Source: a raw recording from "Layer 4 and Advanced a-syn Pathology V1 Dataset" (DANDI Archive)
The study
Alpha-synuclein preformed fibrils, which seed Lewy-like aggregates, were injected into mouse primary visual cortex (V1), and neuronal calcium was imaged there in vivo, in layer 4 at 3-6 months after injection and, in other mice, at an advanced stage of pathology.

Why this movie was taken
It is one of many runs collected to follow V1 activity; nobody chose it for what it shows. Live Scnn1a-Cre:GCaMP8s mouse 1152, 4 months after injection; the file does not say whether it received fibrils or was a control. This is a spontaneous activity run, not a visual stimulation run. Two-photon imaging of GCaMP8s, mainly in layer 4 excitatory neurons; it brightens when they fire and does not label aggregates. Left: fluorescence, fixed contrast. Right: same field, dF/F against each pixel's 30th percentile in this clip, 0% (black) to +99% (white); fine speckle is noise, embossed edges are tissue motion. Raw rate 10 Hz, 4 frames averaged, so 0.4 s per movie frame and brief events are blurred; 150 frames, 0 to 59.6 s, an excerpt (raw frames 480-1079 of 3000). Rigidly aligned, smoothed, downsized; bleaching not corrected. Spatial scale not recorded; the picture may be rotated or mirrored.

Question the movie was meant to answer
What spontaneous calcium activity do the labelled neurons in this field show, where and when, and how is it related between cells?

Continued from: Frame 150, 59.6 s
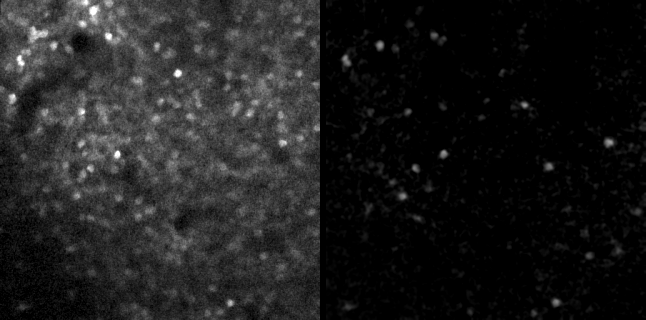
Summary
Layer 4 excitatory neurons in V1 turn thalamic and recurrent cortical input into spikes, and the resulting calcium entry brightens GCaMP8s. Throughout this minute the network stayed sparse: a changing minority of somata, at most about twenty clearly active at once, responded while most neighbours stayed quiet. Some responses looked like short bursts, such as the bright-corner cell at 23.2 s. Others were plateaus, probably sustained firing, including the soma beside the presumed vessel shadow, which was active with dips from 0 s, weakened from about 25 s and was silent by about 34 s. Activity was richest in two phases, about 18 to 22 s and 28.8 to 33 s. The second began with the largest coordinated recruitment, about fourteen scattered somata between 28.0 and 28.8 s; smaller groups came on near 14.4, 17.2, 38, 43.6 and 59.6 s, and each then split as its cells decayed on their own schedules. Activity drained by 36.0 s, partly recovered toward 48.0 s, was lowest from about 52.8 to 56 s and was recovering by 59.6 s. Diffuse rises came and went, lifting silent cells and neuropil alike, without a burst of the whole population.

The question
The movie answers this partly. It clearly shows where and when the brighter cells respond: scattered somata, with mostly staggered turnover and responses lasting from about a second to tens of seconds. Frames at 0.0, 11.6, 22.8, 28.8 and 59.6 s show largely different active sets, with recurring members such as the mid-field soma, which fired near 18 to 22, 26 and 39 s. Most pairs are almost uncorrelated over the minute. The onsets at 28.0 to 28.8 s are the exception: more cells rose together than independent timing of the same traces would give, so a shared input or state change is probable there. The smaller groups could largely be chance, and no group was seen to recur reliably. Averaging to 0.4 s hides spike order, movement clouds weak events, and the percentile baseline understates cells active for most of the clip. No alpha-synuclein effect can be inferred.

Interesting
First, the soma beside the presumed vessel shadow stayed strongly raised for about 27 s, then declined to silence over several more. This could mean sustained drive, high excitability or slow calcium clearance. I am confident of the duration but not the cause; targeted electrical recording with simultaneous imaging would separate spiking from clearance.

Second, neighbouring cells overlapped without staying locked: a touching pair exchanged dominance by 28.0 s, and the pair recruited at 28.4 s diverged after about 33 s. They may share input but differ in excitability. I am fairly sure of the divergence and unsure of any link. Correlations over the full recording, compared with time-shuffled traces and corrected for neuropil, then single-cell optogenetic stimulation, would test it.

Third, the coordinated onset at 28.0 to 28.8 s and the lulls near 36 and 52.8 to 56 s may follow arousal. I am fairly confident of the joint onset, because it outlasted the haze and silent tissue kept nearly the same pattern, but not of its cause. Pupil and running measurements, with a calcium-independent structural marker to track focus, would test this.

